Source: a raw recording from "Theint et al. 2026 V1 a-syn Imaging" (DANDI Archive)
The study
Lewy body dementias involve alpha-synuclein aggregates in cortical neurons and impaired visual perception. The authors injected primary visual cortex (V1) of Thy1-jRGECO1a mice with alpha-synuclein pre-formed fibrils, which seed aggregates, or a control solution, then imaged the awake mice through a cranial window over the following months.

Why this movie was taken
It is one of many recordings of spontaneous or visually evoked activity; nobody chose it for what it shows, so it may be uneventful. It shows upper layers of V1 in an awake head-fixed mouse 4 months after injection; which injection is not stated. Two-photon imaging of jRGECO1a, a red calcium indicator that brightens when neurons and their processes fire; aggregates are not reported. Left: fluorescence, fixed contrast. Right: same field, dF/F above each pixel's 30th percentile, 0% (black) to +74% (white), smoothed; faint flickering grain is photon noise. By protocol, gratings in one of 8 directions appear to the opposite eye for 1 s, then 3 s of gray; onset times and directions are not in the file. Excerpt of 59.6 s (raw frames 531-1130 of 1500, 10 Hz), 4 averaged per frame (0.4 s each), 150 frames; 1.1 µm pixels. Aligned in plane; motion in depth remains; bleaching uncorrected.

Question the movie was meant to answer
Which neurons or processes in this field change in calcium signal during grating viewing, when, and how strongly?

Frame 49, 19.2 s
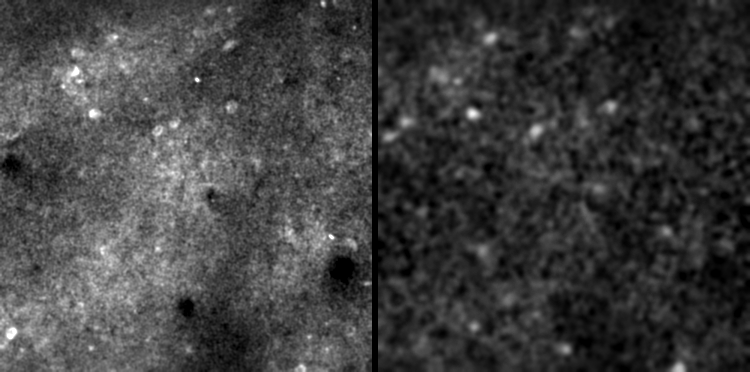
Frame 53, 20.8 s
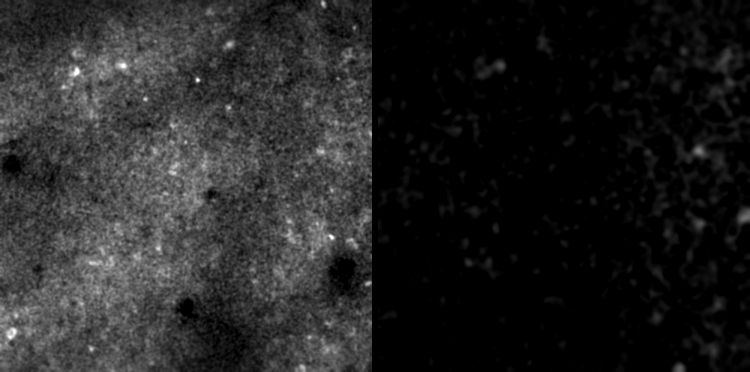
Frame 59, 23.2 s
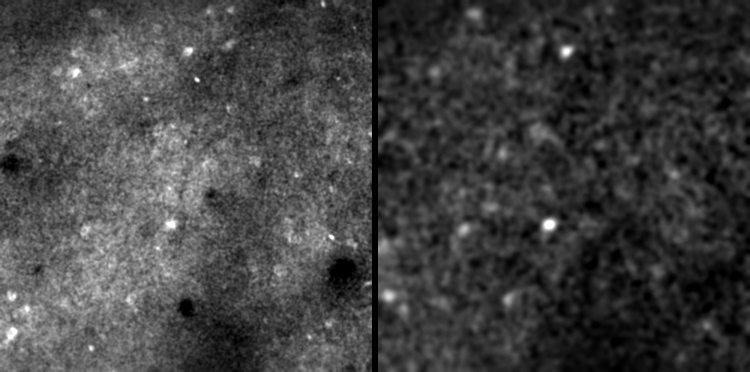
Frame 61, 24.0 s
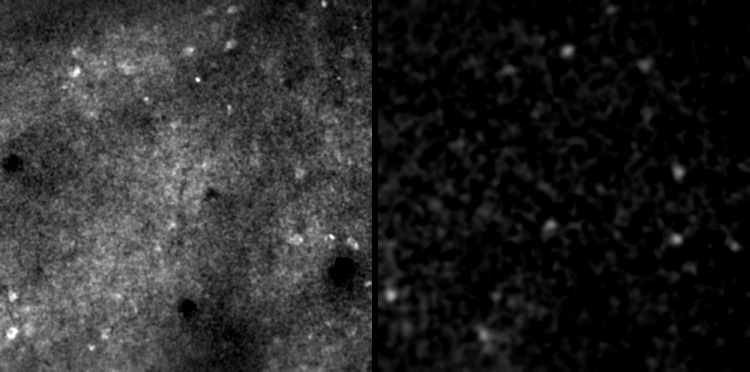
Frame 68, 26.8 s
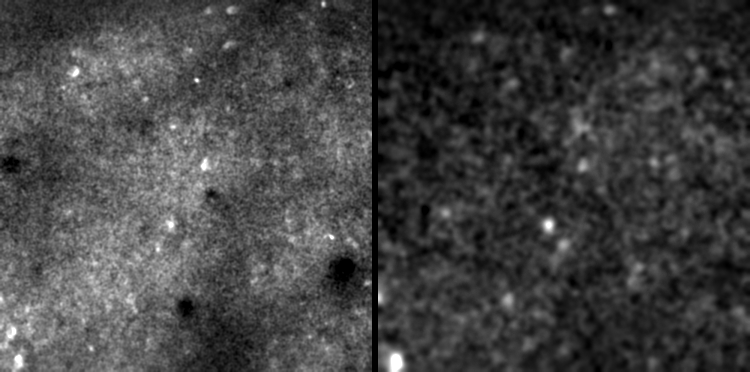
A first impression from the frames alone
Neighbouring neurons take consecutive beats, and each repeats every 16 s. The notes mostly treat this site as one cell. The frames suggest two fixed positions. The upper soma is weak at 15.2 s, very strong at 30.8 s and strong at 46.8-47.6 s. The lower soma is weak at 19.2 s, strong at 34.8-35.6 s and strong at 51.2 s. Each therefore recurs about every 16 s, one beat (4 s) apart, for three rounds. The bright static spot beside the largest vessel holds its place in these frames, so a registration jump does not explain the switch. If eight directions run in order at 4 s (inference), 16 s separates opposite directions of one orientation. The two cells would then be orientation-tuned neighbours with preferences one direction step apart. Mixed tuning among neighbours is established in mouse V1; seeing it from timing alone, without a stimulus log, is what is notable. The first firing of each is weak in dF/F.

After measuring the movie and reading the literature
Two touching visual neurons answer successive grating presentations
Two neighbouring neurons in a mouse's visual cortex lit up at different times, about one stimulus step apart and roughly every 16 seconds over one minute, which fits neighbours preferring different gratings, an arrangement already well known in mice.

Mouse primary visual cortex intermingles cells preferring different grating orientations, so touching neurons that answer different stimuli are expected. The first reader proposed that two adjacent somata fire on consecutive 4 s beats, each repeating every 16 s.

First, what could not be tested or failed. There is no stimulus log and only 59.6 s of the recording. The 16 s recurrence is significant for each cell alone but not after correction: p=0.26 and 0.34 against the best of nine lags, familywise p=0.86 and 0.41 over 119 ROIs. The population here shows no 16 s similarity.

What is seen holds up. Two ring-like somata sit 15.7 um apart; strong events in one add little at the other, while the static spot and field stay put. All six claimed events are there, four strongly: upper at 15.2 (weak), 30.8-31.2 and 46.8-47.6 s; lower at 19.2 (weak), 34.8-36.0 and 51.2 s. A further lower event at 2.8-3.6 s fits. Expected beats rank highest in each cell, but lower's 19.2 s beat barely beats an off-schedule one, and small off-schedule rises occur in both. Averaging cannot create two sites; the short excerpt could flatter a chance rhythm.

Is the grating the cause? All four grating movies have a near-4 s field rhythm as main in-band period; neither spontaneous movie does. Patterns of active cells recur after eight beats in three of four grating movies and neither spontaneous one, here also without the pair. Mouse 170 is the exception. By inference the gratings came in a fixed list of eight, and two stimulus-driven neighbours with different preferences is the best account (about 0.8).

That 16 s separates opposite directions, with preferences one step apart, is not established (about 0.35). A same-mouse movie has a marginal 16 s peak (p=0.03), but mouse 295 peaks at three and five beats, hinting at a fixed, non-sequential list. Depth motion is unlikely, though the relevant correlation lies near the edge of its random range. Chance firing keeps about 0.15.

The preprint could not be opened. The nearest paper opened, PMC5078743, already describes horizontally mixed orientation preferences, using ordered gratings. Others opened report weak clustering with diversity and tuned cells in Thy1-jRGECO1a mice. Nothing biological is left as new, and with the injection unstated nothing bears on alpha-synuclein. An ordinary finding from one pair, scored low.

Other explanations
1. One soma displaced in plane: excluded; positions 15.7 um apart while the static spot and field hold. <0.02.
2. Depth motion exposing different cells: unlikely, about 0.03. Structure around the pair correlates with the median at 0.72-0.77 (upper events) and 0.75-0.78 (lower; all-frame median 0.76). Against my reading: upper-mean versus lower-mean correlation, 0.871, is near the bottom of the random 95% range 0.868-0.905.
3. Real but spontaneous or state-driven firing that falls on 16 s by chance: about 0.15. For: familywise p 0.86 and 0.41, few events. Against: field-wide joint count 8 of 119 (p=0.018) and the 8-beat recurrence.
4. Stimulus-driven, but the list is fixed and not sequential, so the two items per cell are not opposite directions: about 0.4; suggested by 295's 3- and 5-beat peaks.
5. Soma plus dendrite of one neuron: disfavoured by two ring-like somata lit at different times.

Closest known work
Nearest: PMC5078743 (opened as passages). Same: two-photon imaging in mouse V1, differently oriented neurons mixed horizontally in salt-and-pepper fashion, ordered repeated gratings; it states that tuning from a fixed sequence did not differ significantly from randomised. Differs: many cells, known stimulus times, no alpha-synuclein. Left as new: nothing biological; only this one pair read from timing without a log.
PMC4974656 (opened as passages): tuning similarity falls with distance (length constant about 38 um) despite substantial diversity. Differs: populations, known stimuli.
PMC6181368 (opened as passages): Thy1-jRGECO1a mice, V1, 8 directions, tuned cells. Differs: anaesthetised; no neighbour-pair analysis in the passages read.
PMC8643497 (not opened; hit): cortical dysfunction in an alpha-synuclein seeding model; abstract opening does not concern neighbour tuning.

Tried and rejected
Tests the claim needs: (a) stimulus log comparison - cannot be run, no log; (b) full 1500-frame 10 Hz recording - cannot be run, only the 59.6 s excerpt; (c) two-soma versus displacement - run, passed; (d) shuffle of recurrence - run by permuting beats, because circular shifts barely alter an autocorrelation: passed uncorrected, failed best-of-9-lags and familywise; (e) neuropil coefficient 0, 0.7, 1.0 - upper unchanged, lower's 19.2 s event drops to 6th; (f) population 16 s similarity - not found here (p=0.89), while the same test finds 32 s.
Other results against: ROI counts here are 5 of 119 at 4 beats (p=0.13) and 4 of 119 at 8 beats (p=0.23); the same count finds 20 of 115 at 8 beats in 295 (p=0.0002). Lag-8 significance depends on beat phase, in 5 of 10 phases here. Field matching to 750 and 767: no match, cross-correlation <=0.09.
Could processing have made it? Four-frame averaging limits timing to 0.4 s steps but cannot create two sites; each pixel's fixed 30th-percentile baseline cannot alternate two sites; both were measured in the left panel, not the dF/F panel. Display clipping hides peak heights. The excerpt (600 of 1500 raw frames, under two 32 s cycles) could have made a chance 16 s run look regular; that is not excluded. In-plane motion is excluded; depth motion is only unlikely.

